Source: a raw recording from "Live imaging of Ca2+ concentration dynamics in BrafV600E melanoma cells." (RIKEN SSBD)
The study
The authors ask what triggers Ca2+ transients in mouse tumour cells, used as a proxy for prostaglandin E2 secretion. The collection includes intravital two-photon movies, whole-mouse bioluminescence, and 3-minute recordings of cultured parental or Tbxa2r-knockout cells in six dishes, filmed in sequence as medium and then thromboxane receptor agonists were added.

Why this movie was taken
It is a medium-only control, one of several. Serum-starved BrafV600E mouse melanoma cells lacking the thromboxane A2 receptor express GCaMP6s (brighter when cytosolic Ca2+ rises). Wide-field, 40x. Left: GCaMP6s in grey, fixed contrast, gamma 0.7. Right: dF/F of the same field, black (0) through red and yellow to white (1 or more). 19 frames, about 10 s apart (4 s exposure), 0 to 181 s; 0.568 µm per pixel. The time of addition is not recorded (inferred: around the start); no earlier step in this dish is listed. Limits: F is each pixel's 20th percentile over the movie, background included; field-wide brightness changes were subtracted; movement and focus shifts also appear in dF/F, while a rise lasting the whole movie does not. Frames are binned 5 x 5, hot pixels rejected, lightly smoothed. Brief events between frames could be missed.

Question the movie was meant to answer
Does cytosolic Ca2+ change in receptor-knockout cells given medium alone, and if so in which cells and when?

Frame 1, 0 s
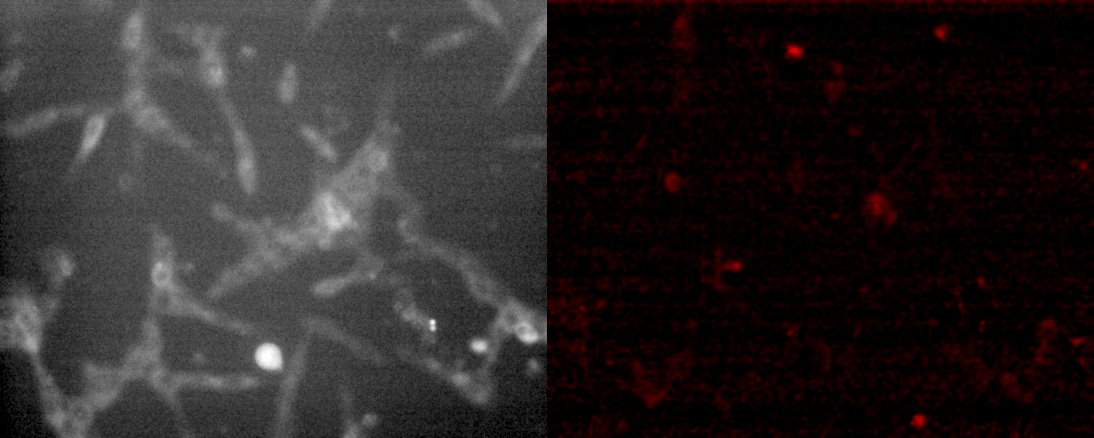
These melanoma cells are mostly at rest, with cytosolic Ca2+ low across the field. They lie spread as spindles with long processes, many touching in strands and clumps, and their GCaMP6s signal is dim to moderate. In other cells, Gq-coupled receptors such as the thromboxane receptor activate phospholipase C; the IP3 it makes releases Ca2+ from the ER [PMC13039517], and pumps then clear it within seconds to minutes. Raised Ca2+ can activate cytosolic phospholipase A2, freeing arachidonic acid for prostaglandin E2 synthesis, which is why the transients serve as a proxy for secretion; in kidney epithelial cells, though, only about one transient in ten led to detectable release [PMC10945702]. These cells lack the thromboxane receptor and get only medium, so any response would have to be spontaneous or come from other inputs, such as flow or ATP released by disturbed neighbours.

No cell is firing strongly, but three spread cells start modestly above their own baselines: one in the central clump, the upper cell of the vertical strand near the top left, and a short oval cell near the top. Each shows weak dF/F on its body, which could be residual Ca2+ or slight movement; one frame cannot separate these. Several small rounded bodies, perhaps loosely attached cells or fragments, also show dF/F. A large round body is very bright in GCaMP6s yet shows almost no dF/F, so it is not above its own baseline; it may be a rounded, possibly dying cell with steadily high Ca2+, or simply thick and reporter-rich.

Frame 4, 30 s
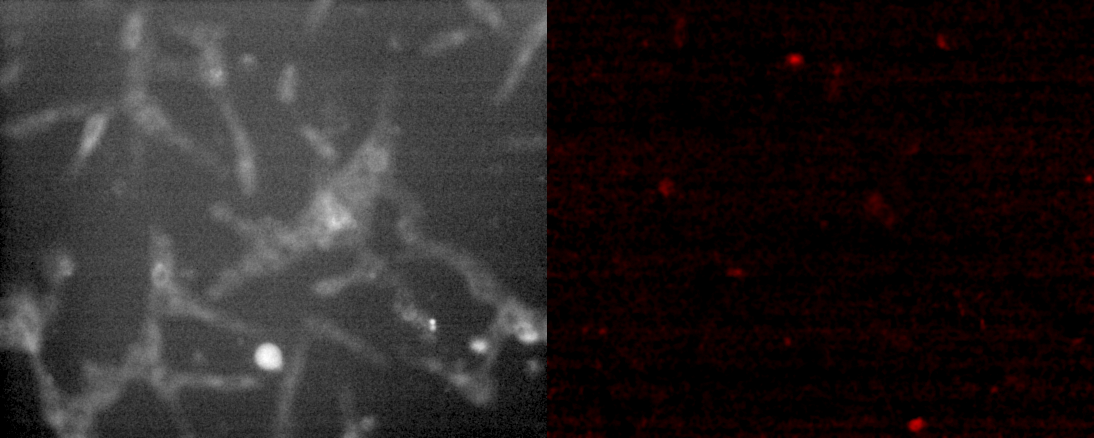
Two spread melanoma cells near the top hold a probably raised Ca2+ through the first 30 s, while most others rest. The upper cell of the vertical strand and the short oval cell stay roughly a quarter to a third above their own baselines, in place and along their bodies, with the strand cell starting to weaken by 30 s. Stable neighbours such as the long upper-right spindle show no such excess, so bleaching or lamp drift would not explain it; recovery from handling is one possible source. The faint dF/F over the lower clumps at 0 s has faded by 30 s. No wave passes along the touching strands.

One cell in the central clump is less steady: its weak dF/F drops at 10 s, returns at 20 s along with a thin process above it, and is weaker again at 30 s. These swings are about a tenth of its signal, larger than the few per cent seen in steady cells, so small IP3-driven Ca2+ releases are plausible, although slight motion of overlapping cells could contribute.

Several small rounded bodies shift position by a few micrometres, so they are probably loosely attached or floating, and their dF/F largely reflects movement rather than Ca2+ signalling. The large round body remains bright and steady.

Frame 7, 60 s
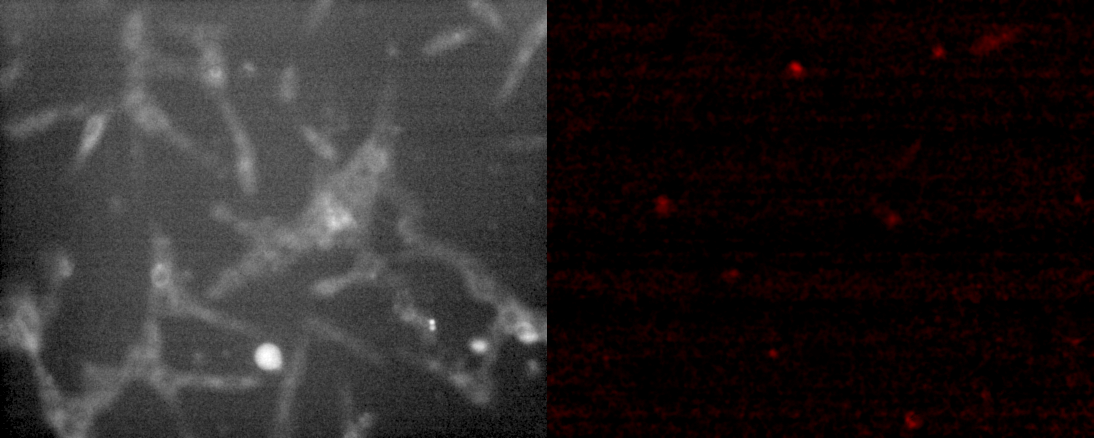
One spread melanoma cell has begun a brief-looking Ca2+ rise. The isolated spindle near the upper right edge is silent in dF/F through 50 s. At 60 s its GCaMP6s brightens by about a third over its surroundings, along most of the cell body, and the dF/F follows the outline of the cell without the bright and dark edges a shift would give. The rise looks weak partly because background is included in F, and the next frames must show whether it lasts.

Without the thromboxane receptor or added agonist, the likely source is IP3-driven ER release through another input, such as ATP acting on P2Y receptors, or Ca2+ entry through stretch-sensitive channels; the movie cannot tell which. No neighbour brightens with it, so this looks cell-autonomous rather than a spreading wave.

The two cells near the top that began above baseline come down together between 30 and 50 s, without changing position, as if clearing a small Ca2+ load. The central cell dips at 40 and 50 s and regains part of its signal at 60 s. The other spread cells stay at rest, and the small rounded bodies keep drifting, which supports movement as the source of their dF/F.

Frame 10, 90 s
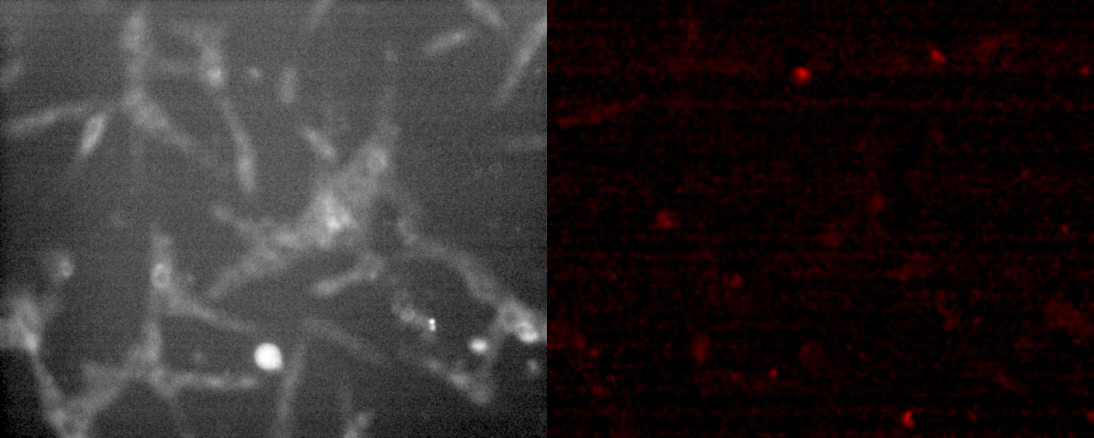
The spindle near the upper right did not sustain its rise: from about a third above baseline at 60 s it is back near rest at 70 and 80 s, with only a faint trace at 90 s. A small ER release cleared by SERCA and plasma membrane pumps could end this quickly. It is a single-frame event, but well above that cell's earlier frame-to-frame variation.

By 90 s, weak dF/F appears over many separate cells: the lower-left clump, the right-edge clump (already faint at 70 s), the upper-left spindle (starting at 80 s) and the central clump. The large round body, steady until now, rises by about 5%. The background brightens in the same frame, and such scattered, shallow gains, without a front moving between touching cells, fit residual illumination or focus change better than a shared Ca2+ response. Two cells exceed the shared gain. The upper-left spindle is up by about a fifth, with signal following the cell's length. An upright, elongated cell in the lower-left strand is up slightly in this one frame, too early to judge. In the central clump, the thin process turns dark at 90 s while its surroundings brighten, so that cell may be losing Ca2+.

Small rounded bodies keep drifting, some now with crescent-shaped dF/F, as movement would produce.

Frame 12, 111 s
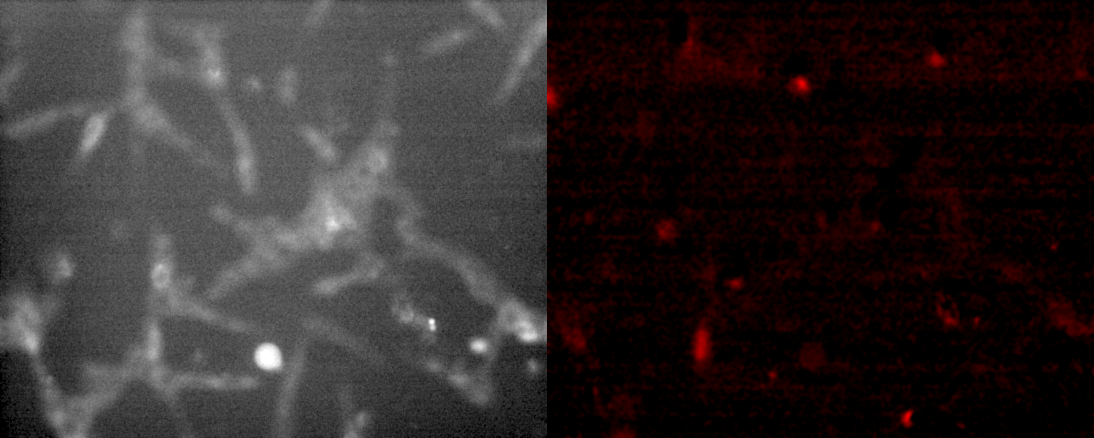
One spread melanoma cell is now raising its cytosolic Ca2+, the most convincing candidate so far. It is the upright, elongated cell in the lower-left strand, between the ring-like cell above and the branch point below. Its dF/F is already faint at 90 s, strengthens at 101 s and is highest at 111 s, when its GCaMP6s is roughly half again above rest after allowing for a shared field gain of under 10%. The total light across the cell climbs as much as its peak, and the cell stays in place without sharpening much, so movement or refocusing is an unlikely cause. With no thromboxane receptor or agonist, the source is probably spontaneous ER release or Ca2+ entry. Its touching neighbours rise no more than the field does, so no wave is spreading.

The cell in the central clump does the opposite: body and upper process stand out together as a dark silhouette in dF/F, down by about 15 to 20%, which fits one cell settling to a lower Ca2+, though slight movement could add to it.

The upper-left spindle, the best candidate at 90 s, has faded by 111 s, so its rise was brief or not real. The vertical strand near the top left shows paired bright and dark edges and has widened, which suggests movement, and the small rounded bodies keep drifting.

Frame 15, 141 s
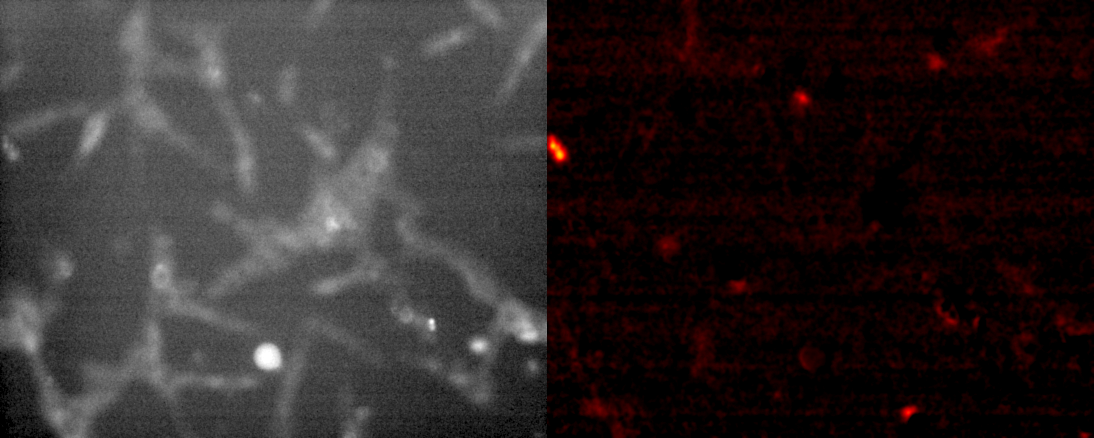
The elongated cell in the lower-left strand is bringing its cytosolic Ca2+ back down. Its dF/F peaks at 111 s, is only a little lower at 121 s, drops at 131 s and at 141 s keeps about a third of its rise, while the cell stays in place. A rise over 20 to 30 s and a slower fall fits one small spontaneous transient, probably cleared by SERCA and plasma membrane pumps. Its touching neighbours show no matching rise and fall, so it remained local.

The spindle near the upper right, the same cell that rose at 60 s, brightens again along its body: slightly at 131 s and by about a third over its surroundings at 141 s. A second rise of similar size in the same isolated cell, with little change around it, makes spontaneous Ca2+ release more likely than a fluctuation. The lower-left clump also gains weak dF/F from 131 s, too faint and recent to call a transient.

The strongest dF/F comes from a small paired body entering at the left edge and moving several micrometres per frame. It is probably a floating cell or fragment, so its signal reports arrival rather than Ca2+ release.

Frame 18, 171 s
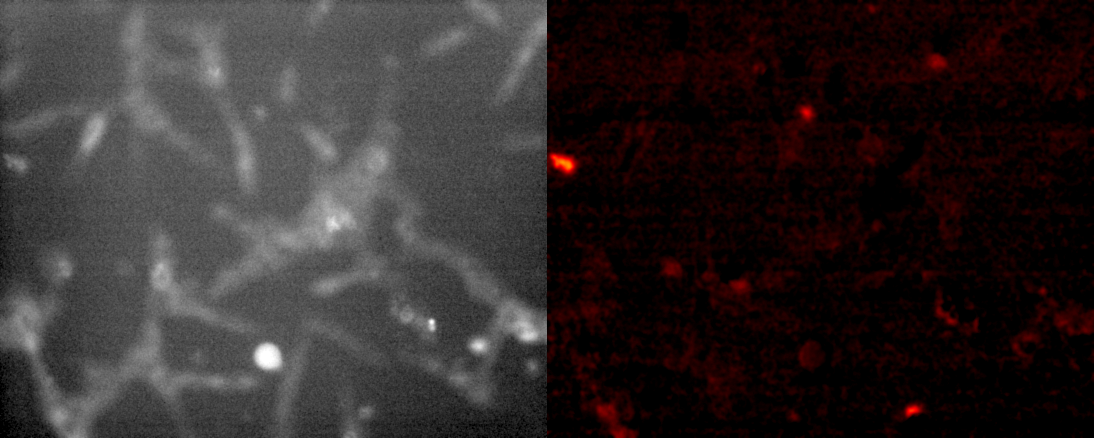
Most spread melanoma cells remain at rest as the recording nears its end, with no strong transient and no wave along the touching strands. The spindle near the upper right completes its second small Ca2+ rise: its signal stays up at 151 s, eases at 161 s and is back near baseline at 171 s. This event lasted about 30 s, and it began some 80 s after the same cell's first; two events are too few to call an oscillation. The elongated cell in the lower-left strand loses its last trace of dF/F by 151 s and does not fire again, so it made a single transient.

The lower-left clump is the exception: its dF/F persists and is somewhat stronger from 151 to 171 s, beyond the small gain shared by the field. A cell there may hold a slightly raised Ca2+, but a thin line of signal along the adjoining strand suggests slight movement or refocusing as well.

The paired body at the left edge turns as it drifts inward, supporting a floating cell or fragment. Without receptor or agonist, these cells show sparse, local Ca2+ activity.

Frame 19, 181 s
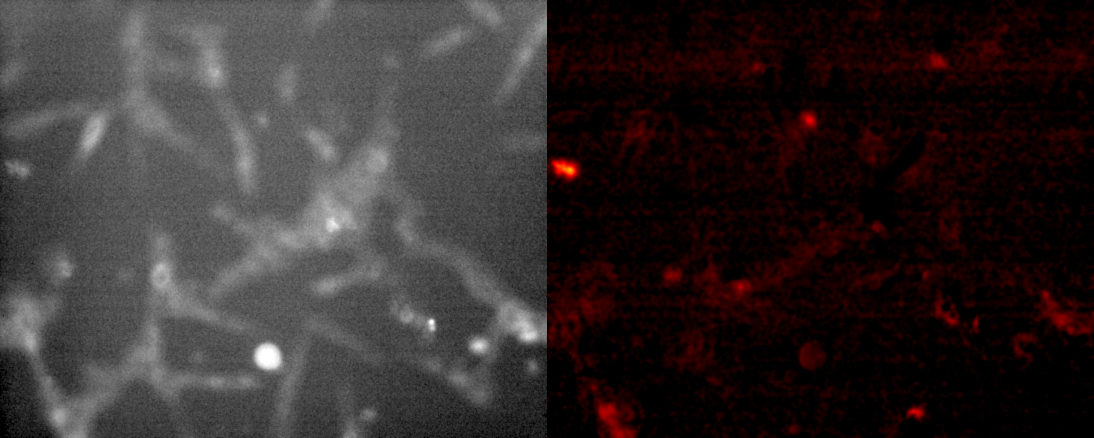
The melanoma cells end the recording largely at rest, with no strong transient and no wave along their contacts. The lower-left clump brightens further in dF/F, so its shallow signal has lasted since 131 s. A cell there may hold raised Ca2+, through slow ER leak or Ca2+ entry, but a gradual focus change would look similar. Several unconnected cells gain faintly in the same frame: the right-edge clump, the lower arm of the central clump and the large round body. That shared timing favours a focus or illumination change for them. The lower-left clump gains several times more than they do, so a shared lamp change alone does not account for it, and its cause stays open.

The paired body at the left edge drifts a few micrometres further, as a floating cell or fragment would.

Over three minutes without receptor or agonist, the clearest transient is the local rise in the lower-left strand around 111 s, followed by the upper-right spindle's two smaller events at 60 s and 141 to 161 s. Medium alone evoked no visible population response, though brief events between frames could be missed.

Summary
In many cells, Gq-coupled receptors drive IP3-mediated Ca2+ release from the ER; SERCA and plasma membrane pumps then clear it. Raised Ca2+ can activate cytosolic phospholipase A2, supplying arachidonic acid for prostaglandin E2. These melanoma cells lack the thromboxane receptor and receive only medium, and most stay quiet for 181 s, spread as spindles and touching strands. A few show small, local Ca2+ activity. Two cells near the top start a quarter to a third above baseline and come down between 30 and 50 s. The isolated spindle near the upper right rises by about a third at 60 s, is near rest by 70 s, and rises again at 141 to 161 s. An elongated cell in the lower-left strand gives the clearest transient: it rises from about 90 s, peaks at 111 s roughly half above rest, and is back by 151 s without recruiting its neighbours. From 131 s the lower-left clump gains signal, strongest at 181 s; focus may contribute. From 90 s the field brightens, adding a gain of several per cent to many cells. Drifting small bodies, some travelling 40 to 50 µm, and the pair entering at the left edge produce much of the strongest dF/F.

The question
Partly answered. No strong, widespread or propagating Ca2+ response is visible in these knockout cells. The lower-left strand cell (90 to 141 s, peak at 111 s) and the upper-right spindle (60 s; 141 to 161 s) probably have small local transients. The early decline in two top cells, the flicker in the central clump and the lower-left clump from 131 s are less certain. The frames at 60, 111 and 141 s show this best. The movie cannot link any event to medium, because the addition time is unknown and no pre-addition baseline is identified. Other recordings help: another medium-only knockout field has isolated, larger single-cell transients, and so does a parental dish with nothing added, so such events need no medium addition. In the recording of this dish four minutes later, with 10 nM I-BOP, several spread cells brighten more strongly, so the reporter can show larger rises. Brief events or a rise lasting the whole movie would be missed. Nor does a small transient prove secretion: in kidney epithelial cells, prostaglandin E2 release was switch-like, with a Ca2+ threshold [PMC10945702].

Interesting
1. The transients stay within single cells. The lower-left cell does not excite the cells it touches, and the upper-right spindle rises twice, about 80 s apart, with no visible contacts. This could mean cell-autonomous ER release, weak gap-junction coupling, or too little released ATP to excite neighbours. Confidence is moderate that the rises are Ca2+, low for the cause. Faster imaging with a Ca2+-insensitive reference, dye-transfer assays, and apyrase or P2Y blockers would test it.

2. A cell in the central clump flickers by about a tenth of its signal from 0 to 80 s, then body and process darken together by 15 to 20% from about 90 s. Two cells near the top also start high and fall by 50 s. They may have started with raised Ca2+, perhaps from handling, and recovered at different times. Confidence is low to moderate, since bright overlapping cells turn small shifts into dF/F changes. Longer pre-addition imaging with a volume marker and z-stacks would separate these.

3. The large round body stays very bright, while a beaded body beside the right-hand strand slides by about half a micrometre, with crescent-shaped dF/F from about 101 s that this movement could explain. They could be dying or blebbing cells, which might release ATP to neighbours. Confidence is low; rounding for mitosis or debris could look similar. Annexin V, propidium iodide and DNA staining would tell.

